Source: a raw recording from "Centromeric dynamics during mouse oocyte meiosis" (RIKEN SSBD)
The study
Confocal time-lapses of mouse oocytes in meiosis, on SUMO, PIAS ligases (which attach SUMO to proteins), Sgo2 and PP2A at centromeres, and on centromeric cohesion.

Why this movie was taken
It is one of several recordings of oocytes expressing dominant-negative PIAS tethered to kinetochores by a fusion to CENP-C. Here the linker is, by its name, a cleavable Rec8 fragment (mNeonGreen-PIAS(dn)-Rec8f-CENP-C); a companion set has a non-cleavable one (nc). The collection appears meant to compare the two. Left panel: fluorescence, with the fusion in green and H2B-mCherry (chromosomes) in magenta, as a maximum projection of 10 planes 2.6 µm apart, so depth is lost. Right panel: transmitted light, middle plane only. The field is 30 µm (0.119 µm per pixel). There are 145 frames, about 5.58 min apart, from 0 to 803.2 min. The meiotic stage at the start is not recorded, and no treatment time is given. Jumps of the whole field are probably the microscope re-centring. Images are smoothed, with gamma 0.8 and one fixed contrast per channel, so a weak channel can show mostly background; bleaching is uncorrected. The recording was not chosen for what it shows and may be uneventful.

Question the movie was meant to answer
Where is the tethered fusion over time, does its signal change, and how do the chromosomes behave while it is expressed?

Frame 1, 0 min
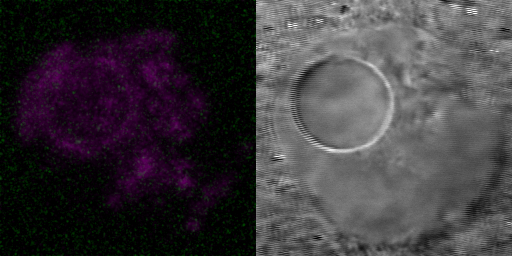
This is a mouse oocyte still arrested in prophase I, with its germinal vesicle (the large nucleus) intact. The sharp-rimmed sphere in transmitted light, about 12 µm across, is too small to be that nucleus and is almost certainly its nucleolus. The smooth, granule-poor area around it is nucleoplasm, bordered by coarser cytoplasm. H2B-mCherry marks uncondensed chromatin that wraps the nucleolus and extends in patches through the nucleoplasm. That resembles the surrounded-nucleolus arrangement of fully grown oocytes, though the projection merges chromatin above and below.

In normal meiosis, CDK1 activation breaks down this nucleus, chromatin condenses into 20 bivalents, and a spindle aligns them. Separase then cuts Rec8 cohesin along the arms so that homologs part, while Sgo2–PP2A protects Rec8 at centromeres. The experiment uses CENP-C to place dominant-negative PIAS at kinetochores, probably to disturb local SUMO attachment. The Rec8 linker should let separase, where active and unopposed by protection, release the PIAS and mNeonGreen from CENP-C.

No centromeric mNeonGreen foci stand out from the scattered noise. A weak diffuse signal is higher in the surrounding cytoplasm than in the nucleus, so the fusion may already be made but kept out of the nucleus. Cytoplasmic autofluorescence would look similar, so low expression cannot be excluded. H2B-mCherry is faint, as expected while chromatin is still spread out, though low expression could contribute.

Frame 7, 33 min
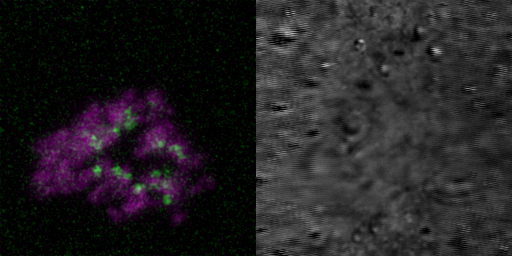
The oocyte has resumed meiosis: its germinal vesicle breaks down and its nucleolus dissolves, as expected when CDK1 becomes active. The nucleolus shrinks from about 12 µm to 10 µm by 17 min and about 3.5 µm at 22 min, and is gone from the imaged plane by 28 min. The smooth nuclear border, clear at 11 min, is lost by about 22 min as granular cytoplasm moves in. The chromatin collapses where the nucleolus was and draws into one brighter, clumped mass, so compaction has begun, but single bivalents cannot be resolved.

The fusion then appears as faint foci on chromatin at 28 min and clear ones at 33 min, mostly facing the central gap. They are probably clustered centromeres, bound through CENP-C. Until 17 min the weak diffuse signal was lower in the nucleus than around it, and that contrast is gone by 22 min. Such rapid loading just after breakdown suggests that a cytoplasmic pool gained access to the chromosomes, though meiotic phosphorylation could also have promoted binding.

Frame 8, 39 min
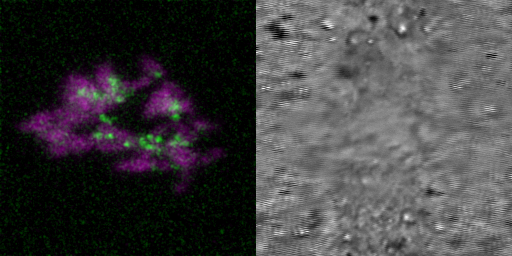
The chromatin is continuing to condense and starting to separate into individual chromosomes. In five minutes the H2B-mCherry mass has become narrower lobes with dark clefts between them, and blunt projections now stick out at its edge, although single bivalents still cannot be counted.

The fusion has sharpened on centromeres: several blurred patches now read as groups of small separate foci, most clearly below the central gap. Further loading, tighter centromeric chromatin and clusters coming apart could all contribute, and projection may hide some of the 40 expected kinetochores.

Most foci still lie along the gap, some at the very tip of the chromatin, while chromatin without foci extends outward. Mouse centromeres sit near chromosome ends, and in surrounded-nucleolus oocytes they cluster at the nucleolus, so this inward orientation is probably inherited from prophase. Early microtubules inside the group could also hold kinetochores there, but they are unlabelled. The persistent signal gives no sign of linker cleavage, as expected this early.

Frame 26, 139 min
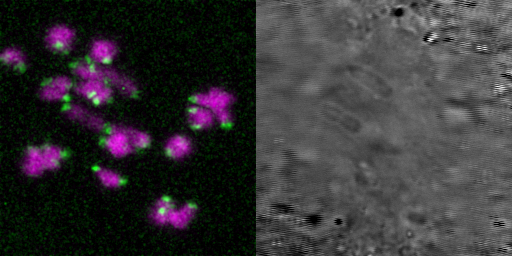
The oocyte has resolved its condensing chromatin into separate bivalents and dispersed them, as in early prometaphase I. Individualisation is quick: distinct compact bodies are present by 56 min, and from 73 min they spread apart, some reaching the edge of the field. In normal mouse oocytes, growing microtubules carry chromosomes outward before they gather into a belt. Similar forces probably act here, but no stable belt or plate has formed by 139 min. That could reflect early timing or disturbed kinetochores, and without a control it cannot be assigned to PIAS(dn).

The inherited inward orientation of centromeres is lost by 56 min. Several bivalents carry fusion foci at opposite ends, as expected for homologous kinetochore pairs. Some are stretched, one about 6 µm long at 89 min, which suggests poleward pull on chiasma-linked homologs, though incomplete compaction could contribute.

Fusion loading peaks at about 70–90 min, and by 139 min the brightest foci have lost roughly a fifth of that peak while H2B-mCherry has not. Every resolved group still carries foci. A slow loss hours before anaphase does not suggest separase cleavage, since separase should still be inhibited; bleaching or exchange at kinetochores is likelier.

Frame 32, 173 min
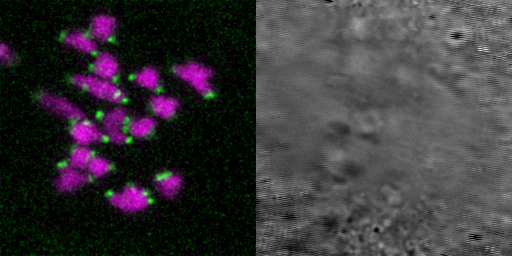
The oocyte is gathering its dispersed bivalents into a loose band and turning many of them onto a shared axis, which suggests that a bipolar spindle is organising around them. Between 162 and 173 min the scattered groups close up, and several stretched bivalents lie nearly parallel across the band, with fusion-marked centromeres at opposite ends. This is what poleward pull on homologs still joined by chiasmata would produce, although microtubules are unlabelled and attachments cannot be judged directly.

Bivalents at the flanks often keep both centromeres toward the group while their arms bulge outward. In normal oocytes, chromosomes sit this way in the prometaphase belt around the spindle, so the same arrangement is probably forming here. It is incomplete: some bivalents remain apart, and one lies at the field edge.

PIAS(dn) at kinetochores has therefore not blocked initial gathering, though a delay cannot be excluded without a control. The fusion foci persist, with no sign of linker cleavage.

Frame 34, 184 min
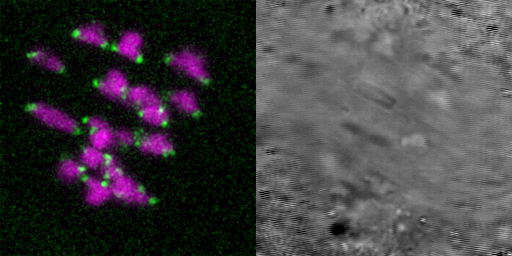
The oocyte's bivalents are becoming bi-oriented on a common axis before they have lined up in a plate, which strengthens the case for a bipolar spindle. By 184 min most well-resolved bivalents lie nearly parallel, drawn out with the fusion at opposite ends. One spans about 6.5 µm between its terminal foci, as expected if homologous kinetochores are pulled poleward while chiasmata and arm cohesion hold them together.

The outlying bivalent, cut off by the field edge at 173 min, moves several micrometres toward the group and takes the same tilt, with foci at both ends, so it has probably been captured by the spindle. Congression remains incomplete: bivalents are still staggered by more than 10 µm along the axis, and a crowded cluster at one flank keeps several foci facing inward.

Kinetochores carrying PIAS(dn) can thus apparently attach and bear tension. Foci persist on stretched bivalents, giving no sign of linker cleavage.

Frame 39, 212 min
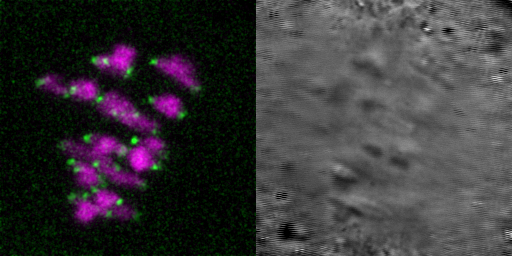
The spindle is bringing lagging bivalents into the band one at a time, but it has not yet formed a metaphase plate. The long bivalent lying toward one pole at 184 min keeps its stretched, bi-oriented shape and moves about 3 µm toward its neighbours between 195 and 201 min, joining the group by 206 min. Such a step suggests forces on sister-kinetochore pairs that already pull in opposite directions. The small outlier further along stays poleward until 206 min and is only modestly closer at 212 min. Bivalents remain staggered by more than 10 µm along the axis.

In the crowded flank cluster, several bivalents turn onto the shared axis by 195 min, with fusion foci now at outer ends, so bi-orientation is spreading there. Granules stay out of the zone around the chromosomes, as expected for a spindle.

Centromeric foci persist, but their slow dimming continues, to about three quarters of the early prometaphase peak. Focus and overlap add flicker to single foci. The gradual course fits bleaching or exchange better than separase cleavage. Whether PIAS(dn) slows alignment cannot be judged without a control.

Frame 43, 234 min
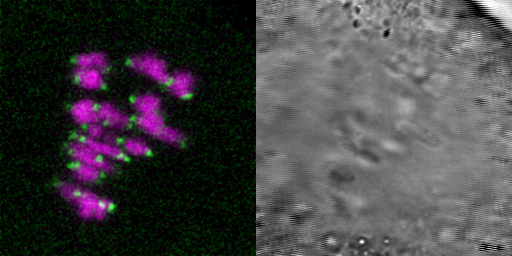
The spindle has brought in a poleward laggard, but it still holds the bivalents in a loose, stepped band, as in late prometaphase I. The small outlier remains behind at 218 and 223 min, then can no longer be seen apart by 229 min, having probably merged with its neighbours.

In the crowded flank cluster, bi-orientation is now widespread: several bivalents pack side by side, with the fusion at opposite ends. One bivalent elsewhere still spans about 6.5 µm, so homologs apparently remain linked under tension.

Alignment is not a one-way process. At the other flank, two overlapping bivalents slide apart along the axis between 229 and 234 min, one toward each pole. Unequal poleward pulls or weak centring forces could explain this. Two staggered groups remain there, with a gap between them.

Centromeric foci persist at about 70% of their peak brightness, still fading slowly and without a step, so linker cleavage is not evident. Whether PIAS(dn) contributes to the imperfect alignment remains open.

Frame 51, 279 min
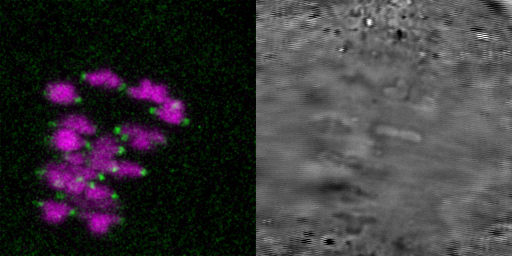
The spindle is holding its bivalents under tension but not gathering them into a plate: alignment has stalled or become a tug-of-war. Along one flank, bivalents that lay side by side at 240 min slide past one another and stand end to end by 251 min. They form a row about 16 µm long by 257 min. The bivalent at its poleward end closes on its neighbours at 262 min, then stands apart again by 273 min. Weak centring forces or unstable attachments would allow this shuttling.

Bi-orientation persists. One bivalent at 279 min is about 5 µm long in fluorescence and appears as a matching rod in transmitted light, with the fusion near its ends. The shared axis also swings by about 15° between 240 and 251 min, suggesting that the whole spindle, or the oocyte, turned.

Centromeric fusion remains on the bivalents but has faded to a little over half its peak, while H2B-mCherry is nearly unchanged. Homologs have not parted, so separase is probably still inhibited, and this slow loss is likelier bleaching or exchange than cleavage. About four hours after breakdown, incomplete alignment is not yet clearly abnormal.

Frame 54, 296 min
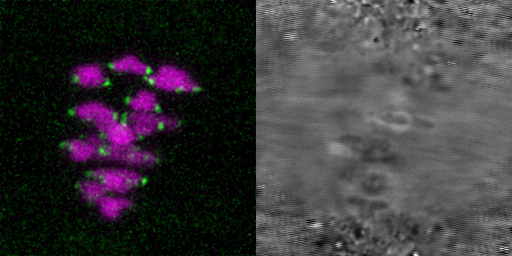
The spindle still holds the bivalents bi-oriented but does not align them, so the tug-of-war continues with little net progress. The band remains about 16 µm deep along the axis, and the end-to-end row along one flank persists, perhaps 1–2 µm shorter. Its two most poleward bivalents overlap into one broad body by 290 min, so apparent tightening is partly projection.

Bi-orientation is easier to see as the crowded cluster opens into tiers. Two bivalents lying over each other at 290 min, with four foci between them, stand side by side by 296 min, each with fusion at opposite ends. Small sideways movements could do this, as could the spindle rolling about its long axis, which would rearrange overlaps without changing attachments.

The centromeric fusion persists at a little over half its peak brightness. The thin bivalent's outer focus fades faster, but its chromatin blurs too, so loss of focus is likelier than linker cleavage there. No homologs have clearly parted, consistent with separase remaining inhibited.

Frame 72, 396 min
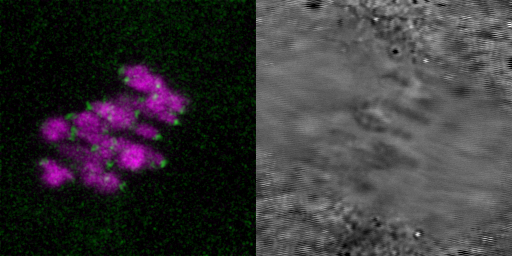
The spindle briefly pulls its bivalents into a tighter band, then loses that order, so the tug-of-war continues about six hours after breakdown. By 318–329 min the end-to-end row has shortened and bivalents stack more nearly in tiers, so alignment was not permanently stalled. By 340 min, however, a compact chromosome stands out on one poleward side. It remains well separated at 363 min, has company at 379 min, and lies close to the group again by 396 min. At 357 min the band has also loosened toward the other pole.

The first outlier carries fusion foci at both ends at 340–346 and 357 min, one facing the group and one facing away. It is therefore most simply a bivalent with both homologs present and its centromeres on opposite sides, displaced toward one pole, not a homolog that has come apart early. Its outer foci are harder to see later, probably through focus. Unequal pull, or an attachment that is not yet stable, would explain its excursion. There is no coordinated anaphase.

The shared axis tilts by roughly 20° by 363 min, with the transmitted-light texture tilting similarly, suggesting that the whole spindle or oocyte turned.

Centromeric fusion remains but has fallen to about a third of its peak. Companion oocytes with the non-cleavable linker fade by a similar amount before anaphase, so linker cleavage is not needed to explain it; bleaching, exchange or falling CENP-C occupancy could.

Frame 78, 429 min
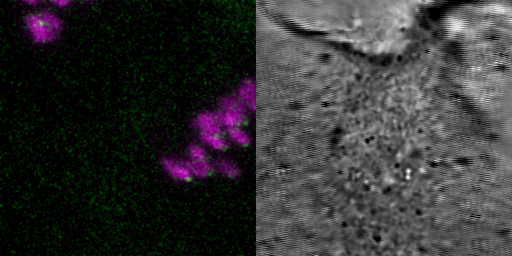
The oocyte enters anaphase I between 418 and 424 min, about 6.7 hours after breakdown. The outliers rejoin a tighter, though still uneven, band by 413–418 min and then segregate with the rest. At 424 min two chromosome sets lie about 14 µm apart, and by 429 min more than 20 µm, the gap free of visible laggards. Such synchrony implies APC/C activation, with separase cutting arm Rec8 and chiasmata released. PIAS(dn) therefore did not prevent homolog separation.

The fusion foci drop abruptly, to about half or less of their level just before, between 413 and 424 min, faster than the slow fading before it. Separase cutting part of the linker would fit this timing. The band also blurs at 418 min, however, and non-cleavable companions dip at anaphase too, if rather less, so focus and movement account for some of it. Release is not complete: weak foci survive, many on the poleward sides, as expected for centromeres leading.

The cell surface now dips toward the granular zone between the sets, possibly an early cytokinetic furrow, though re-centring could have brought this edge into view.

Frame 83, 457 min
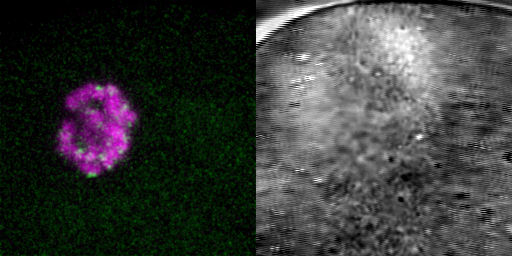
The oocyte is finishing anaphase I: one homolog set gathers into a compact cluster, while its partner leaves the field. The curved row of chromosomes at 435 min, with two small bodies ahead of it on the poleward side, absorbs them by about 441–446 min. It already forms an open ring, about 9 by 12 µm, at 441 min, and keeps that form to 457 min. Chromosomes probably sit around the spindle axis, and the set has tilted from edge-on toward face-on as spindle or cell turned, though clustering in telophase could also contribute. No nucleus forms around them, as expected between meiosis I and II.

The surface indentation remains at 435 min and seems deeper, strengthening the case for a furrow, but it then leaves view, so neither completed division nor this set's fate (egg or polar body) is shown.

Fusion foci, first mainly poleward and then around the ring, brighten again to nearly their pre-anaphase level by 457 min. Crowded centromeres, a better depth or fresh loading could each do this, so the anaphase dip was not lasting loss. Native centromeric Rec8 is protected only until late telophase I in mouse oocytes [PMC8629431], so lasting protection of the linker should not be assumed. Diffuse cytoplasmic signal also rises. It does so in most companion oocytes with a non-cleavable linker, so it is not evidence of released fusion.

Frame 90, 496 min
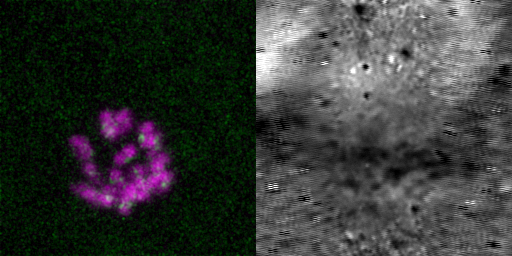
The oocyte is moving from meiosis I toward meiosis II: its compact telophase cluster loosens into distinct chromosomes without an interphase nucleus re-forming. The set stays clumped until 469 min, clefts open by 480 min, and by 496 min separate rods and compact bodies form an open ring about 12 µm across. Most are probably dyads, sister chromatids still joined at their centromeres, but single chromatids cannot be ruled out. In normal oocytes, CDK1 activity rises again and a new spindle builds around the dyads. This could spread them, though rotation toward face-on may also reveal gaps; there is no plate yet.

Because broad cytoplasm fills the 30 µm field around this set, it probably belongs to the egg rather than the polar body, which is not seen.

Centromeric fusion persists about 75 minutes after anaphase onset, many foci on the ring's inner side at 485–491 min, although it looks sparser at 496 min. Protected linker would fit, as would fresh fusion loading after separase is inhibited again; focus and bleaching complicate the dimming.

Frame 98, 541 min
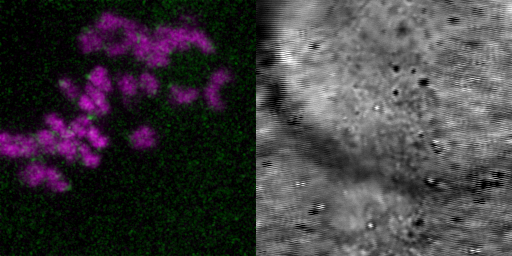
The oocyte's chromosomes spread out as the compact set left by meiosis I gives way to meiosis II assembly. The 12 µm ring breaks open by 513 min into rods and small bodies that cover about 20 µm by 524 min, with no plate yet. In companion oocytes with either linker, the set also spreads into a loose ring or scatter at this stage before it gathers, so spreading alone does not show failed alignment. A new spindle pushing dyads outward would explain it. Some small, isolated bodies could be single chromatids, though closely paired bodies at 519–524 min also fit dyads, and projection prevents counting.

A broader, fainter group enters near the main one by 530 min and forms a 16 µm band by 541 min. It is probably the partner homolog set: it is blurred, lies at another depth, and overlaps a rounded cell outline that now crosses the field. The combined 27 µm span therefore comes from two sets, and the first set is itself drawing into a denser band by 541 min. Which set belongs to the egg and which to the polar body is not settled by these frames.

Fusion foci become sparse, at about a tenth of their early peak, while H2B remains clear. Bleaching, depth, centromere turnover and some linker release are all possible.

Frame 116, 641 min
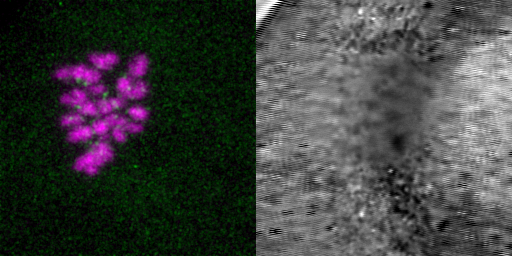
The oocyte is now gathering its chromosomes around what is probably a meiosis II spindle. Only one set remains in view, in broad cytoplasm bounded by a smooth surface, which makes it likely to be the egg's.

Loose bodies at 558–575 min draw into a group about 11 by 15 µm by 641 min. Rods turn roughly parallel by 591–608 min, while fine streaks run along the same axis through a granule-poor zone. Alignment still fluctuates: one body stands slightly apart at 625–630 min and is no longer separate at 641 min.

Many fusion foci lie between bodies paired along this axis, clearest at 625 min. Dyads whose sister centromeres remain joined while their arms point outward would look like this, favouring retained centromeric cohesion, although projection cannot exclude some single chromatids. The weak foci persist without obvious further loss, so linker release is incomplete or has been offset by reloading.

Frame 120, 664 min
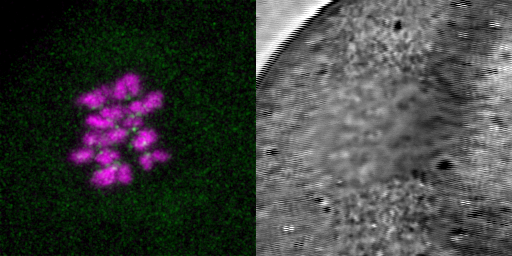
The meiosis II spindle keeps turning its chromosomes onto its axis without compacting them into a plate, much like the unsettled prometaphase seen in meiosis I. The thick body trailing at one flank at 641 min closes up with its neighbours by 653–658 min. By 658 min many rods lie nearly parallel, several end to end across a central gap. That gap partly refills by 664 min, so it was a fluctuation or a change of overlap, not anaphase. The group still spans about 12 µm along the axis, roughly as before. The spindle itself is clearer: fine streaks run along the same axis through a granule-poor zone about 12 µm wide.

Fusion foci still sit mostly between rods, facing the gap at 658 min. This continues to favour dyads joined at their centromeres, since freed chromatids would probably disperse with centromeres leading poleward. Overlap still prevents counting. The foci remain weak but present, with no step loss to suggest fresh linker cleavage.

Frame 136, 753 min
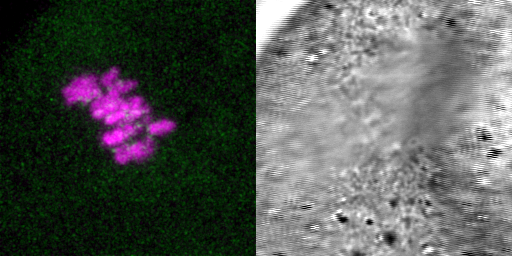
The meiosis II spindle narrows its chromosome band without completing a plate. Two tiers of near-parallel rods at 680–692 min loosen by 708 min, when bodies on both poleward sides stand out across about 13 µm. From 725 min they draw together, and by 753 min most lie in a tilted band about 7–8 µm deep along the spindle axis, with one rod still jutting poleward. This order, tightening after another loosening, suggests that centring forces are gaining on unequal pulls or shifting attachments, although overlap may exaggerate the compaction.

The granule-poor spindle zone remains and no two sets part, so there is no anaphase II. Eggs normally arrest at metaphase II with APC/C held back, so a lasting hold would be expected here.

Many fusion foci still lie between rods, clearest at 680–692 and 736 min, favouring dyads with joined centromeres. By 753 min tightly packed chromatin hides many of them, but the strongest foci are about as bright as at 692 min. The slow fading of meiosis I has therefore levelled off, and nothing suggests fresh linker cleavage.

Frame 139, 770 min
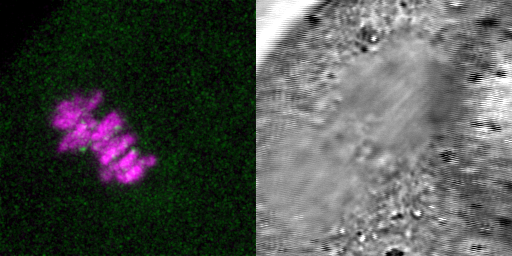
The meiosis II spindle draws in a poleward laggard and brings the chromosomes closer to a metaphase II plate. The jutting rod first pulls clear of the band at 759 min, then is no longer separate at 764 min, so it probably moved back to the equator, although overlap could hide part of the path. By 770 min near-parallel rods form a row about 13 µm long and mostly 5–7 µm deep along the spindle axis, looser at one flank. Granule-poor, finely streaked zones now lie on both sides of the row, as expected for two half-spindles. Rods and streaks turn together by roughly 15–20°, suggesting that the whole spindle or cell rotated.

Several fusion foci are distinct again near the row's midline, between or beside rods, and no brighter or dimmer than before, so overlap explains why fewer could be picked out at 753 min. No sets part, so joined dyads held before anaphase II remain the best reading.

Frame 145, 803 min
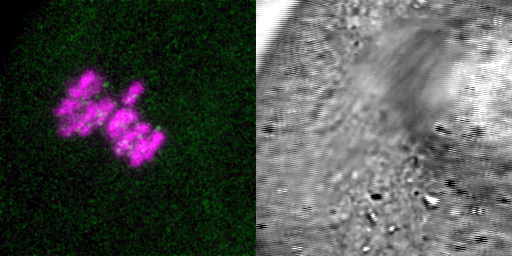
The meiosis II spindle holds most chromosomes in a row near its equator, but one begins to leave toward a pole. A rod juts from mid-row at 786 min, extends through 792–798 min, and by 803 min is set off by a narrow gap as a body about 3 µm long, aligned with the spindle streaks. Unequal pulling on an unstably attached dyad could do this, and an earlier jutting rod returned to the row. Early loss of centromeric cohesion freeing a single chromatid is also possible, but no opposite partner is visible. One body leaving alone is not anaphase II.

The flank that was already looser opens into two tiers by 798 min, with fusion foci between them, which still favours joined sister centromeres there.

Foci remain weak but steady to the end. Linker release therefore remains incomplete or offset by reloading. This excursion is mild beside companion oocytes with the non-cleavable linker, where separate bodies lie well off the plate in meiosis II.

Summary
The oocyte completed homolog separation and built a second spindle, but it held chromosomes unsteadily in both divisions. Its germinal vesicle broke down at about 17–28 min, and the fusion marked centromeres by 28–33 min. Chromatin resolved into bivalents by 56–73 min. By 173–184 min most resolved bivalents were stretched along a shared axis with the fusion at opposite ends, as expected when spindle pull is resisted by chiasmata and arm cohesion. The band tightened and loosened until 413–418 min; the clearest outlier (340–396 min) carried foci at both ends, so it was probably an intact bivalent. Homologs then parted together at 418–424 min, implying that separase cut arm Rec8. One set formed a ring by 441 min and loosened by 496 min without re-forming a nucleus. It spread to about 20 µm by 524 min, as companion oocytes also do at this stage, and the partner set came into view at 530–547 min. A set in egg-like cytoplasm regrouped by 641 min and formed a row by 770 min, with one body jutting free by 803 min. No anaphase II occurred. Microtubules were unlabelled, so spindle forces are inferred.

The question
Partly answered. The fusion sits at centromeres: in clusters at 33–39 min, at opposite bivalent ends at 184 min, mainly poleward at 424–435 min, and often between rods at 658–692 min, which favours joined sister centromeres. Its foci peak at about 70–90 min, then fade steadily to about 80% by 139 min, a little over half by 296 min and a third by 396 min, while H2B-mCherry falls far less. They drop by about half or more around anaphase onset, recover to nearly the pre-anaphase level by 457 min, and settle at about a tenth of the peak from 541 min. Three oocytes with the non-cleavable linker show the same slow fading and a somewhat smaller anaphase dip, so most of the loss is not separase cleavage. Partial cleavage at anaphase followed by reloading is possible but not shown. Chromosomes bi-orient and homologs part despite unstable alignment. In meiosis II, bodies lie well off the main group in many frames of all three non-cleavable oocytes (29 of 39, 16 of 49 and 43 of 44) but in none here or in one cleavable replicate. That suggests lasting tethering is worse for meiosis II chromosomes, with few oocytes; a control without PIAS(dn) is still needed.

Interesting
1. Centromeres acquire visible fusion within minutes of nuclear breakdown (28–33 min). Before that, diffuse signal is lower inside the nucleus than around it, here and in companion oocytes, so a cytoplasmic pool gaining access is the simplest reading; autofluorescence, or phosphorylation promoting CENP-C binding, could contribute. Test: image the whole oocyte while blocking CDK1, and add a nuclear localisation signal to the fusion.

2. Chromosomes leave the band and return in meiosis I (340–418 min) and meiosis II (625–641, 759–764 min), and one is leaving again by 803 min. Non-cleavable oocytes keep bodies off the plate for longer, which could be early loss of centromeric cohesion or failed attachment. I am confident of the instability, less so of its cause. Test: label microtubules, assay cold-stable attachments, count chromatids in spreads, and compare PIAS mutants.

3. Diffuse cytoplasmic mNeonGreen-channel signal rises after about 441 min and stays up while foci are faint. By meiosis II it is also raised in non-cleavable oocytes, so it is not a readout of linker cleavage. New unbound fusion, autofluorescence or imaging nearer the cell surface could cause it. Test: measure it in uninjected oocytes, with immunoblots for the cleaved fragment.

